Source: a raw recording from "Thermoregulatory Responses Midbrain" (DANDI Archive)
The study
The authors warm larval zebrafish, presumably head-fixed, with a laser whose power follows a random wave, and image neuronal calcium in the midbrain one plane at a time while tracking the tail. The collection concerns thermoregulatory responses.

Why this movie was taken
It is one plane (11 of 30) of the field labelled ventral midbrain, which can include adjoining cerebellum and hindbrain, in a 6-day-old mitfa-/- larva (fish 10). Two-photon imaging shows pan-neuronal nuclear GCaMP6s (elavl3:H2B): each dot is a neuron's nucleus, brighter as calcium rises. The vglut2a-mCherry channel is not shown. Left: fluorescence. Right: smoothed rise above each pixel's 30th percentile, scaled by photon noise; fine speckle is noise, and movement or focus drift can also show. Seven raw frames averaged per frame, about 2.9 s apart, 0 to 490.3 s; 1.04 µm per pixel. Rigid drift corrected up to 2 µm; bleaching uncorrected; the first seconds may reflect scan onset. Orientation may be rotated or mirrored. Temperature: 22.1 °C at 0 s, 24.7 at 30 s, 23.8 at 105 s, 26.6 at 145 s, 23.7 at 255 and 275 s, 26.0 at 300 s, 26.6 at 350 s, 24.1 at 490 s. Tail movement took 0-16% of each 10 s.

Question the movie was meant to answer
Does nuclear calcium signal in this plane change during fluctuating temperature, and if so where and when?

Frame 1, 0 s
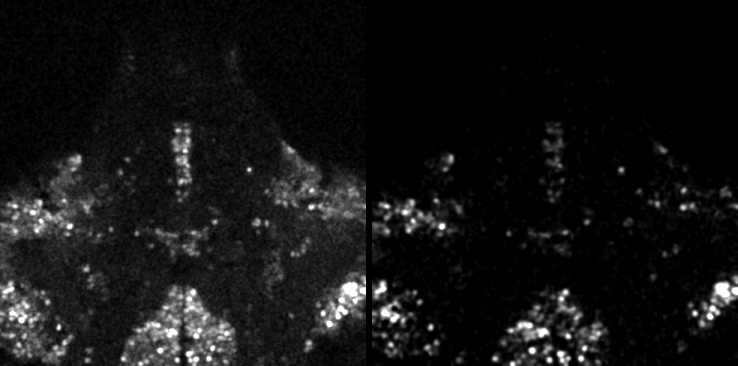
This plane cuts through the ventral midbrain and adjoining hindbrain of a larval zebrafish, where neuronal cell bodies pack into clusters around broad fibre-rich neuropil. H2B keeps GCaMP6s in the nucleus, so each dot is one neuron and the dark expanses between clusters are probably axons, dendrites and synapses, which this sensor cannot report. When a neuron fires, calcium enters the soma and spreads into the nucleus, giving a signal that lags spiking and fades over seconds. The narrow, fibre-rich end is probably hindbrain and the broad, cell-dense end faces the forebrain: in a dorsal plane of another larva laid out the same way, the cerebellum lies on the narrow side of the midbrain-hindbrain cleft and the tectal lobes converge on the other. From back to front, nuclei form a narrow midline column, a sparse band, groups on both flanks, and dense forward masses: one at the midline split by a cell-free seam, and two lateral ones, probably tectum.

In other larval zebrafish work, trigeminal sensory neurons carry heat signals to the hindbrain, where cells encode warming, cooling or temperature level. The fluctuating laser asks whether neurons here follow such signals.

The fish is at 22.1 °C, its coolest, yet nuclei in nearly every cluster stand above their later baseline, most strongly in the forward masses. Other larvae recorded this way also start brighter, so this is probably scan onset, unbleached sensor, or both; one frame cannot show a thermal response.

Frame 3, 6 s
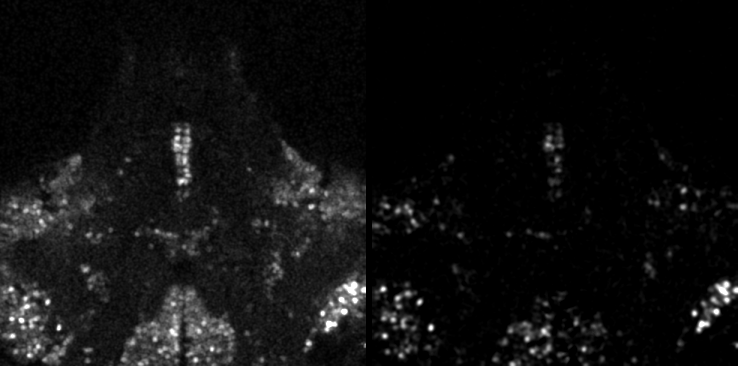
Calcium is falling in most neurons of the plane, quickly and unevenly. The flank clusters fade fastest, much of it by 3 s, and the forward midline mass loses half or more of its elevation within about 6 s; a lone bright nucleus beside one flank cluster nearly vanishes. This speed suits calcium being pumped out and leaving the nucleus after a shared burst of firing, probably triggered by scan onset.

Not every population follows. One lateral mass stays strongly elevated, a few nuclei at the inner edge of the opposite mass stay bright, and the midline column holds its signal, slightly stronger at its hindbrain end. Uniform bleaching should dim all nuclei in similar proportion, so it cannot be the whole explanation, although a small focus shift could add to the differences. The persistent cells may still be firing.

The fish has barely begun to warm, to about 22.3 °C at 5 s, so thermal silencing of cool-activated neurons is an unlikely cause of so broad a fall, though onset and temperature cannot be fully separated here.

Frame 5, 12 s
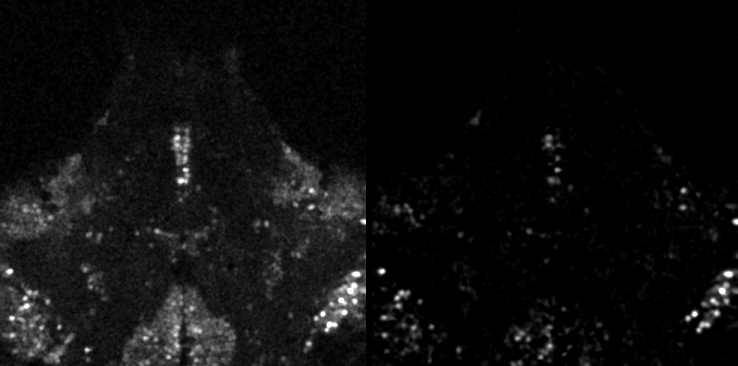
Calcium keeps draining from most of the plane, more slowly than in the first seconds. The flank clusters and forward midline mass continue to fade. The hindbrain end of the midline column, which had held its signal, now declines by about a third, while the rest of the column keeps its elevation. The inner-edge nuclei of one lateral mass also dim, so their persistence was only a slower decay.

The opposite lateral mass is the exception. Many of its nuclei remain strongly elevated 12 s in, longer than a single brief burst would readily explain, so these neurons are probably still firing.

Against the decline, a nucleus at the rear of the fading lateral mass rises sharply from barely visible at 9 s, and another brightens at the far edge of the opposite flank. They may be newly active neurons, but a patch also appears along the hindbrain margin at 12 s, so a small tissue or focus shift could have brought them into the plane. The fish has warmed to about 23 °C, but so few cells cannot be tied to it.

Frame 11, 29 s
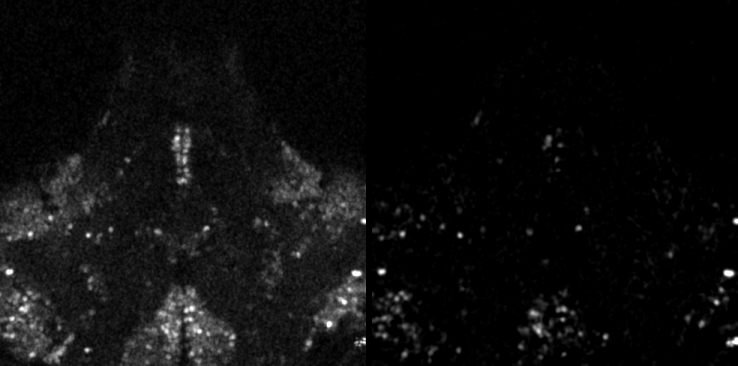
Sustained elevation is ending in the lateral mass that had stayed active: calcium falls step by step in most of its nuclei from 12 to 29 s, probably as firing tapers and calcium clears. The midline column's forward half also collapses, from strong at 21 s to faint at 29 s, as the fish warms from about 23.3 to 24.6 °C. Silencing by warmth is possible.

Other neurons show brief or repeated rises. At 18 s, small groups inside both flanks brighten together, then most fade within 3-5 s, though one nucleus lasts longer. This suggests shared bilateral drive, perhaps linked to tail movement, which took 8% of that 10 s. The rear nuclei of both lateral masses fade after 12 s and return at 26-29 s, as does the nucleus at the flank edge. Repeated synchronous activity would explain this, but the hindbrain margin also brightens at 26 s, so tissue or focus movement remains an alternative even though the tail is almost still.

By 29 s the forward midline mass is rising again as temperature jumps from 23.6 to 24.7 °C. This could be a warming response, but a single rise does not establish one.

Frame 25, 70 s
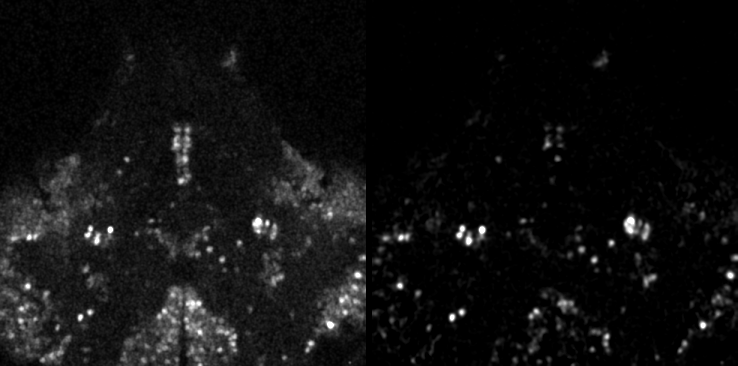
Two mirror-image neuron groups just inside the flanks fire strongly together at 70 s, having been mostly quiet until then. They lie about where small bilateral groups rose at 18 s, so shared drive to both sides remains likely, perhaps around swimming, since the tail moved for 12% of the preceding 10 s. Several members were already dimly visible in place, which favours rising calcium over sideways motion. The hindbrain margin and scattered nuclei farther forward brighten too, however, so a swim could have added a focus shift.

Before this, activity was local and staggered. One nucleus in one of these groups has stayed elevated since the 18 s event, suggesting sustained firing. The forward midline mass lost much of its 29-35 s rise by 44 s, as the fish cooled from 24.7 to 24.1 °C. Many neurons in one lateral mass rose together at 47-56 s, then largely faded by 65 s.

Temperature stays between about 24.1 and 24.7 °C throughout and is near 24.4 °C at 70 s. The midline decline could follow the slight cooling, but the abrupt bilateral burst comes without a matching temperature step and fits a discrete event better.

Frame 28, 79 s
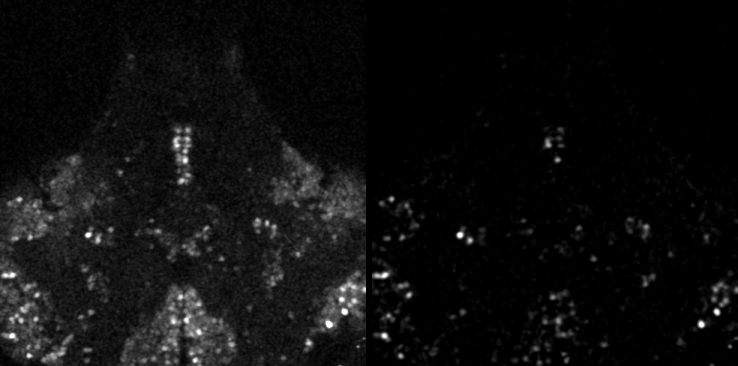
The two mirror-image flank groups are ending their shared burst. Calcium stays high through 73 s, falls clearly by 76 s and is nearly gone by 79 s. A decline over several seconds on both sides suits nuclear calcium clearing after firing stops. One nucleus in one group remains strongly elevated, so that neuron probably fires longer or clears calcium more slowly. Small clusters and scattered cells in front of the groups also fade, some after peaking at 73 s.

As these cells quiet, nuclei in one flank and at the rear of the lateral mass ahead of it brighten from 76 s, and more neurons become elevated in the opposite lateral mass. This could be a later wave of activity. However, the hindbrain margin fades along with the burst, so the tissue may also be settling back into focus after a movement. The midline column barely changes, arguing against a large shift of the whole plane.

Temperature is steady near 24.3-24.4 °C, so a burst and decay this brief give no support for thermal coding.

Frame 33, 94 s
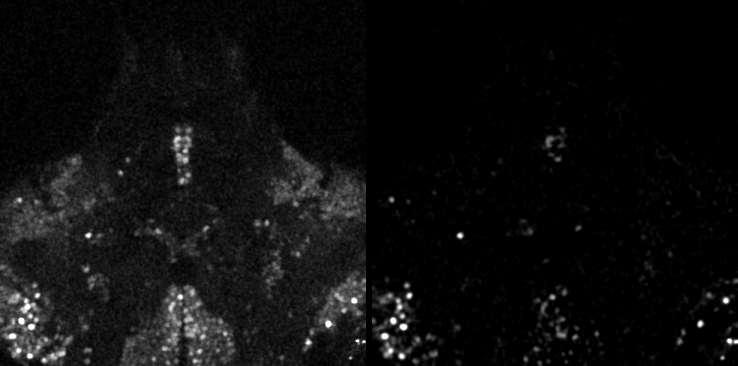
Activity is shifting among neurons within the lateral masses, while the shared flank burst has run its course. Both mirror-image groups lose their remaining calcium by about 85 s, except for the one persistent nucleus, which is still strongly elevated at 94 s and so is probably still firing.

On that nucleus's side, the flank and rear-of-mass neurons that brightened around 76 s have faded by 85-88 s. Nuclei deeper in the same lateral mass rise from 82-85 s, and more are elevated by 94 s. The opposite mass changes its active members too: one nucleus stays bright, some neighbours fade, and others at its outer edge appear by 91-94 s. Neighbours moving in opposite directions, beside a nearly steady midline column and an almost motionless tail, favour staggered firing. Settling back into focus explains the short-lived rear activity less well, though local movement remains possible.

The forward midline mass dips, then recovers modestly from 91 s. The fish warms slightly, to 24.8 °C at 90 s, then begins to cool. The recovery sits near that small peak, but these mixed responses do not reveal a common thermal signal.

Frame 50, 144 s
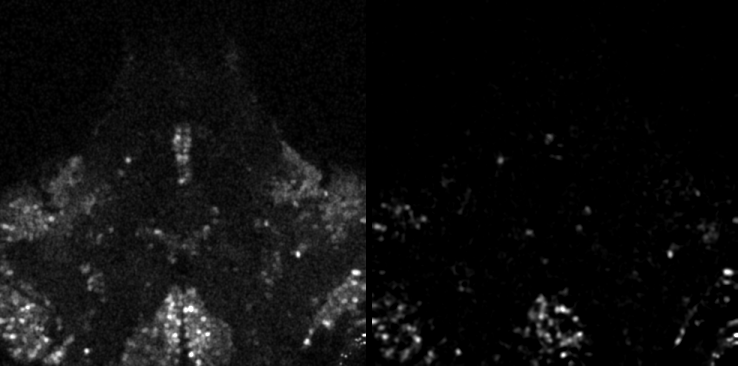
One lateral mass fires hardest here, then activity passes to the forward midline mass. Many neurons across that lateral mass are strongly elevated around 100-103 s and again at 117-126 s, then weaken by 138 s. The tail is almost still through most of this, so swimming does not explain it.

Neurons in the forward midline mass are modest at 126-141 s, then rise clearly on both sides of the seam by 144 s, as temperature jumps from 24.8 to 26.6 °C within 10 s. With the rise near 24.7 °C at 29 s, this makes a warmth-related response more plausible. However, the mass also rose at 103 s, near 23.9 °C, and tail movement resumes here, taking 14% of 140-150 s, so neither temperature level alone nor swimming can be assigned the cause.

The long-active inner-flank nucleus stays bright to 120 s and is nearly baseline by 135 s, so its firing probably ended during warming. One flank activates at 103 s, and a few of its nuclei flare at 135 s; both coincide with hindbrain-margin brightening, so tissue movement may contribute though the tail is still. Rear nuclei of both lateral masses are elevated from 112 to 126 s, favouring shared bilateral firing; only one side is bright at 144 s.

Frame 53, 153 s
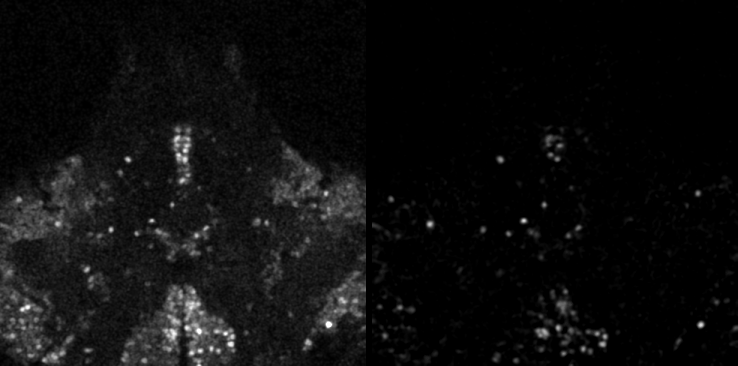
Activity passes from dense populations to scattered single neurons at the warm peak, 26.5-26.6 °C at 145-150 s. On one side of the midline, two isolated nuclei in the sparse tissue between the flank and the midline flare at 147 s. By 150 s several others in and around the band in front of the column have joined, and most are fading by 153 s. This staggered rise and fall suits brief bursts of firing, with nuclear calcium clearing within seconds.

The midline column gains calcium steadily to 153 s, mostly in its hindbrain half; its forward half stays dim. The forward midline mass eases after 144-147 s, mainly on one side of its seam, and its active nuclei shift forward and toward one outer edge, while the other half stays nearly as active. With temperature already back to 26.1 °C by 153 s, this cannot yet distinguish a transient warming response from one that follows temperature.

The bright rear nuclei of one lateral mass also disappear by 150 s. With different nuclei becoming visible across several regions at once, and the tail moving for 14% of 140-150 s, a small focus shift probably contributes, even without clear hindbrain-margin brightening.

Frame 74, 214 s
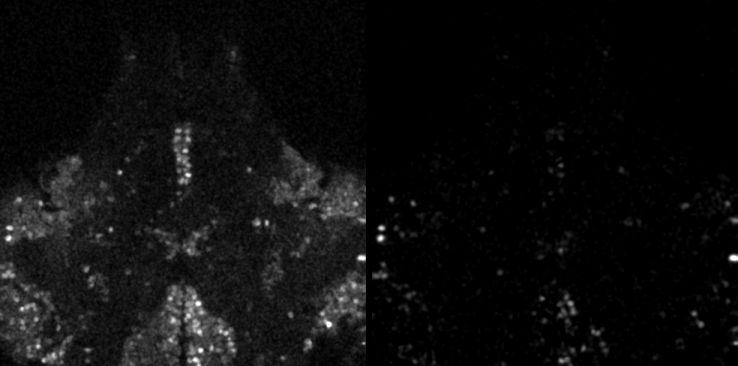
The forward midline mass becomes active again while the fish stays warm, at 25.4-26.2 °C. Its calcium is low at 164-170 s while scattered nuclei in both lateral masses brighten. It rises on both sides of the seam by 179-182 s and again near 206 s, each time around a small warm peak, 26.2 °C at 175 s and 26.0 °C at 205 s; one half then falls by 214 s as the fish cools to 25.4 °C, while the other stays active. This fits a loose tie to warming, although tail movement is also frequent, 8-13% of each 10 s from 170 s.

The midline column's hindbrain half stays elevated to 208 s, then drops sharply, following the same fall in temperature. Its forward half gains calcium between 182 and 200 s. The body of the band in front of it switches on at 179 s and stays raised to about 208 s; the hindbrain margin steps up at the same moment, so a focus shift may contribute.

Brief events continue: rear nuclei of both lateral masses flare at 173 s, an inner-flank nucleus brightens at 206 s with a weaker rise in the mirror group, rear nuclei of one lateral mass flare at 208-211 s, and outer nuclei on both sides at 214 s. Shared bilateral firing is possible, but movement may have brought some nuclei into focus.

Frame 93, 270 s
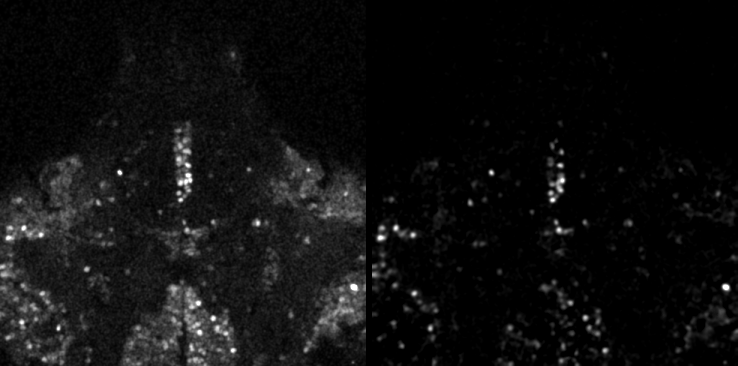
Neurons in the forward half of the midline column become active as a group as the fish cools, while the hindbrain half stays near baseline. Their calcium rises from near baseline at 214 s to strong by 223-226 s, weakens at 232-235 s when the fish rewarms slightly to 24.9 °C, climbs again at 241-255 s as it cools to 23.7 °C, dips around 258-261 s with another small rewarming to 24.2 °C, and is strongest at 270 s near 23.8 °C. The rear edge of the band joins at each step. Dips that track warmings of half a degree or less make cooling-related activity plausible.

The hindbrain half had been active in the warmth, so the two parts of the column now behave oppositely. Distinct warm- and cool-active cells would explain this. So would a slight change of depth with heating, since the column's outline changes, and the column stayed quiet near 23.9 °C at 100-110 s.

By 270 s, neurons along one flank's front edge, an isolated inner-flank neuron and cells in the lateral masses brighten. The flank outlines also change, so movement may contribute. The outer part of one half of the forward midline mass rises at 226, 255 and 270 s, in step with the column.

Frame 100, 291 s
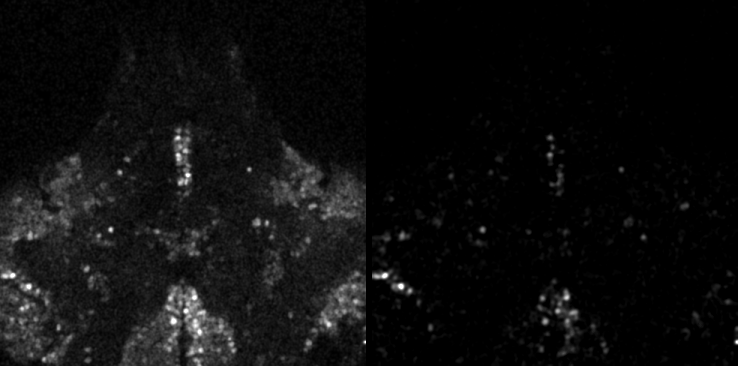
The forward half of the midline column and the band in front of it lose their sustained elevation as the fish rewarms, from 23.7 °C at 275 s to 24.9 °C at 290 s. Band calcium climbs to a peak around 276-282 s while the fish is coolest and the column stays high; both weaken at 285 s, drop sharply by 288 s, and the band is near baseline by 291 s. Their fall begins as temperature turns up, so warming could be silencing neurons active in the cool. The column's hindbrain half rises as the rest falls.

Different neurons then rise. The rear edge of one lateral mass, already faded from its earlier activity by 282 s, brightens from 288 s, and the forward midline mass rises on both sides of its seam at 291 s, as it did near 30 and 144 s. This keeps a response to warming plausible, despite its rise in the cool near 103 s.

However, one set of nuclei replaces another within about 3 s, and the column and flank outlines change too, so a focus shift, perhaps from heating, may contribute.

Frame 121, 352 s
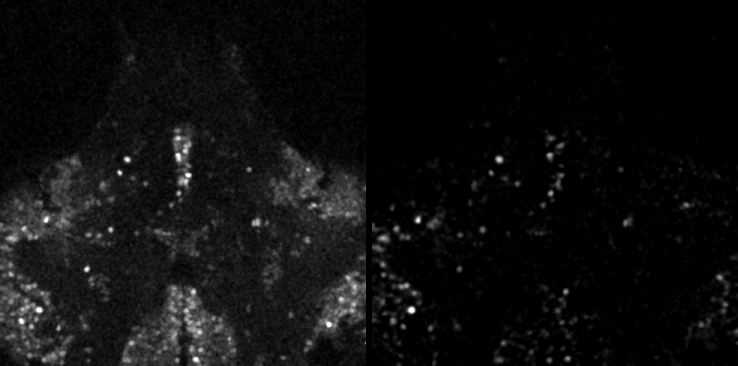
Forward midline neurons follow warmth only loosely. Their calcium is high on both sides of the seam at 299 s, near 26 °C, shifts forward and mainly into one half by 311 s, and is low at 320-332 s, after the fish cools to 25.1-25.5 °C. A partial return in one half at 341 s comes at 25.3 °C, before the next warming, and at the 26.6 °C peak at 350 s the mass is only weakly active. Neither temperature level nor warming onset predicts its activity fully; adaptation or spontaneous activity could account for the rest.

The lateral-mass rear nuclei activate in turn: one side is quiet by 299 s as the other flares, then it too fades by 308-311 s. Outer-flank nuclei flash on both sides at 341 s, suggesting brief shared drive. The column's hindbrain half brightens at 349-352 s with the warm peak, while the band dims.

By 352 s, many neurons in one lateral mass and along the front edge of its flank brighten, with isolated inner-flank cells, much as at 270 s. This may be a recurring ensemble, but the column's outline changes, so a repeated focus shift could also reveal these nuclei.

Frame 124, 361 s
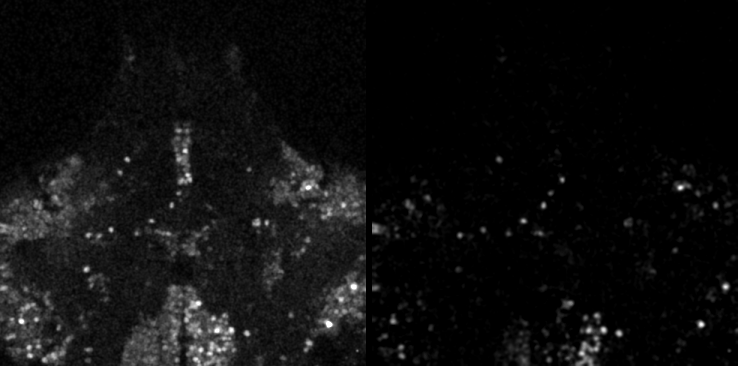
Activity passes to the opposite side of the brain as the fish comes off its 26.6 °C peak, cooling to 25.5 °C by 360 s. The ensemble seen at 352 s breaks up: the brightest nucleus in that lateral mass dims sharply by 355 s, and its flank-edge and inner-flank cells weaken by 358 s. A sparse line of nuclei from the column's forward tip to the band rises at 355-358 s, then partly fades.

At 358 s, many neurons in the far half of the forward midline mass rise together and stay high at 361 s, alongside a small group in that side's flank and a nucleus at the rear of its lateral mass. The mass's other half rises only weakly. Shared drive to one side could explain this, perhaps around swimming, since the tail moved for 14% of 350-360 s. Nuclei also sharpen and the column's outline changes, so a slight tilt of the tissue is a serious alternative. So lopsided a rise, during cooling, does not fit a simple response to warming.

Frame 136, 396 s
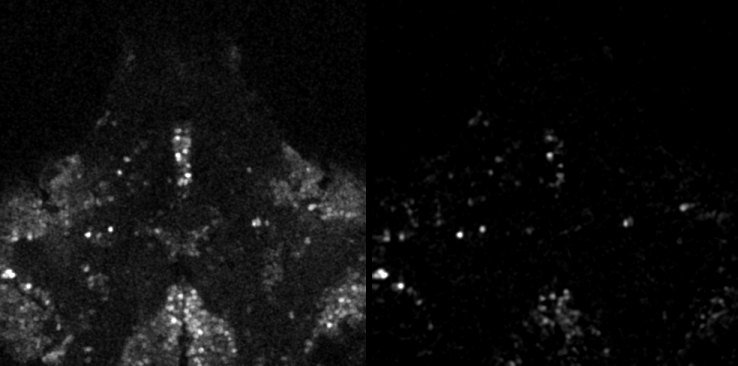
The midline column's forward half and the band in front of it become active together again, while the one-sided midline burst ends. The far half of the forward midline mass loses most of its calcium by 367-373 s, and activity passes briefly through both lateral masses. Column nuclei and the band's rear edge then rise at 379 s, peak at 385 s as the fish dips to 24.8 °C, and weaken from 390 s as it rewarms to 25.7-25.9 °C. This resembles a shorter version of their earlier joint activity, again in step with slight cooling.

At 390-396 s, with that warming, forward midline neurons rise on both sides of the seam, mostly toward the mass's rear tip, and the column's hindbrain half brightens. The exchange repeats the one seen near 291 s and suggests a thermal link, by neural response or by heating that shifts the plane.

One inner-flank neuron, rising from 373 s, stays bright to 396 s, consistent with sustained firing. Lateral-mass rear nuclei flare modestly on one side at 385-388 s and more strongly on the other at 396 s. However, the column's forward tip disappears at 396 s as a patch behind one flank returns, as at 373 s, so recurring focus shifts probably contribute.

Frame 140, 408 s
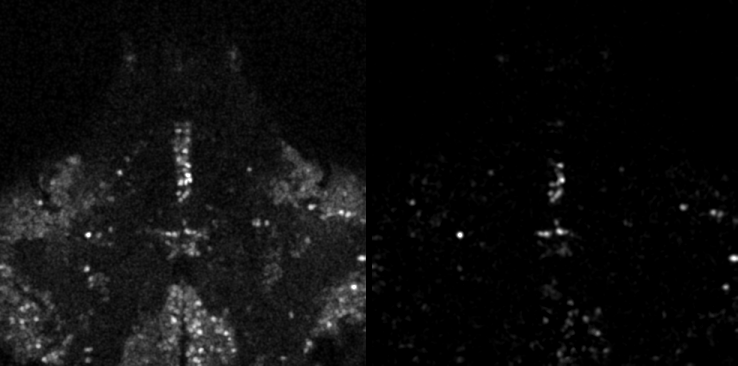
The forward half of the midline column and the rear edge of the band ahead of it are recruited together again, about 20 s after their last joint peak. Column nuclei gain calcium from 402 s and the band follows at 405 s, both strongest at 408 s, as the fish cools from 25.9 °C at 395 s to about 25.0 °C. Repetition with similar members, again during cooling, strengthens a thermal link, but the column's forward tip reappears in the same frames, so a small heat-related change of depth could also produce this ramp.

The rear nuclei of one lateral mass fade stepwise from 396 s to near baseline by 408 s, as expected when firing stops and nuclear calcium clears. A nucleus behind the opposite mass lights at 399 s and stays bright, so activity again alternates between sides. The first side's flank rises only briefly at 399 s.

The forward midline mass loses the activity at its rear tip as the fish cools, leaving mainly cells farther forward in one half. The inner-flank neuron stays bright while its neighbour fades, favouring sustained firing in that cell, with no obvious tie to temperature.

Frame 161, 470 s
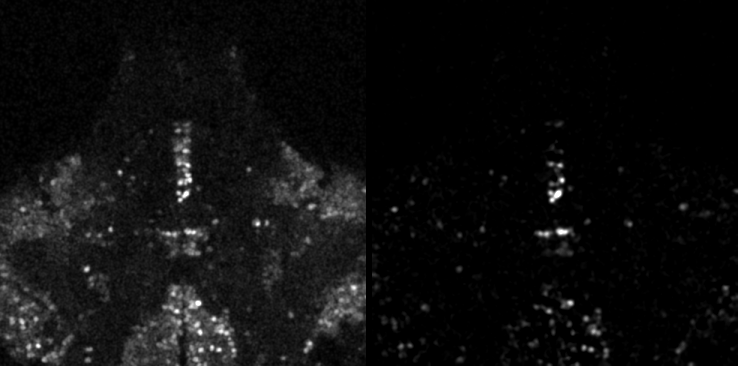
The forward half of the midline column and the rear edge of the band are active together again, repeating with similar members. The band is near baseline at 417 s, both are elevated at 440 s, near 24.6 °C, weak at 449-455 s, near 25.2 °C, and strongest at 467-470 s, near 23.9 °C. Peaks near 385, 408, 440 and 470 s each fall on a cooler spell and the troughs between them on warmer ones, so this rhythm follows the stimulus rather than an internal clock. The column's hindbrain half brightens briefly at 452-455 s, in the warm trough. The cause could be cool-driven firing or heating that shifts the plane: the column's forward tip is lost at 417 s, as a patch behind one flank reappears, and is sharp again at 440 and 470 s.

Other neurons keep different timing. The long-active inner-flank neuron stays bright to 423 s, fades by 432 s and flares again around 461 s. One lateral mass flares briefly at 417 s. A pair at the edge of the forward midline mass stays bright from 417 to 440 s while the band dips and recovers, which focus alone explains poorly.

By 464-470 s that mass is active again, mainly in one half, this time in the cool.

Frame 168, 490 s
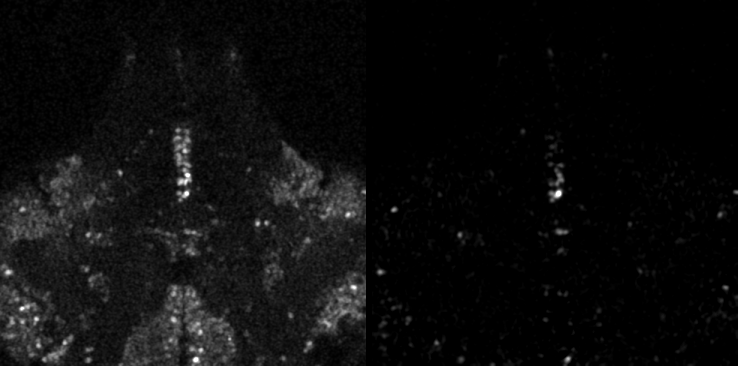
Neurons of the forward midline mass and the band gradually quiet as the recording ends, while the midline column stays partly active. Calcium in the midline mass falls over about 15 s on both sides of its seam, leaving few elevated nuclei by 487-490 s, as expected if firing tapers off. The band's rear edge also dims, but a column nucleus at the end facing it remains strongly elevated throughout. With the column's forward tip still sharp, this divergence favours a real drop in band activity over focus alone. It shows that the two populations can separate despite their repeated joint peaks.

Neurons in one lateral mass rise together at 473-476 s and mostly fade by 484 s; a small group in the opposite flank flares at 481 s, leaving one persistent nucleus.

The fish stays cool, between 23.7 and 24.1 °C, so the column's continued activity fits its association with cooling, while the band's decline in steady cool suggests adaptation or a second influence. Calcium clearly changes during the fluctuations, and in column and band it follows temperature closely over the second half; one plane and one trial cannot tell cool-driven firing from heat-related tissue movement.

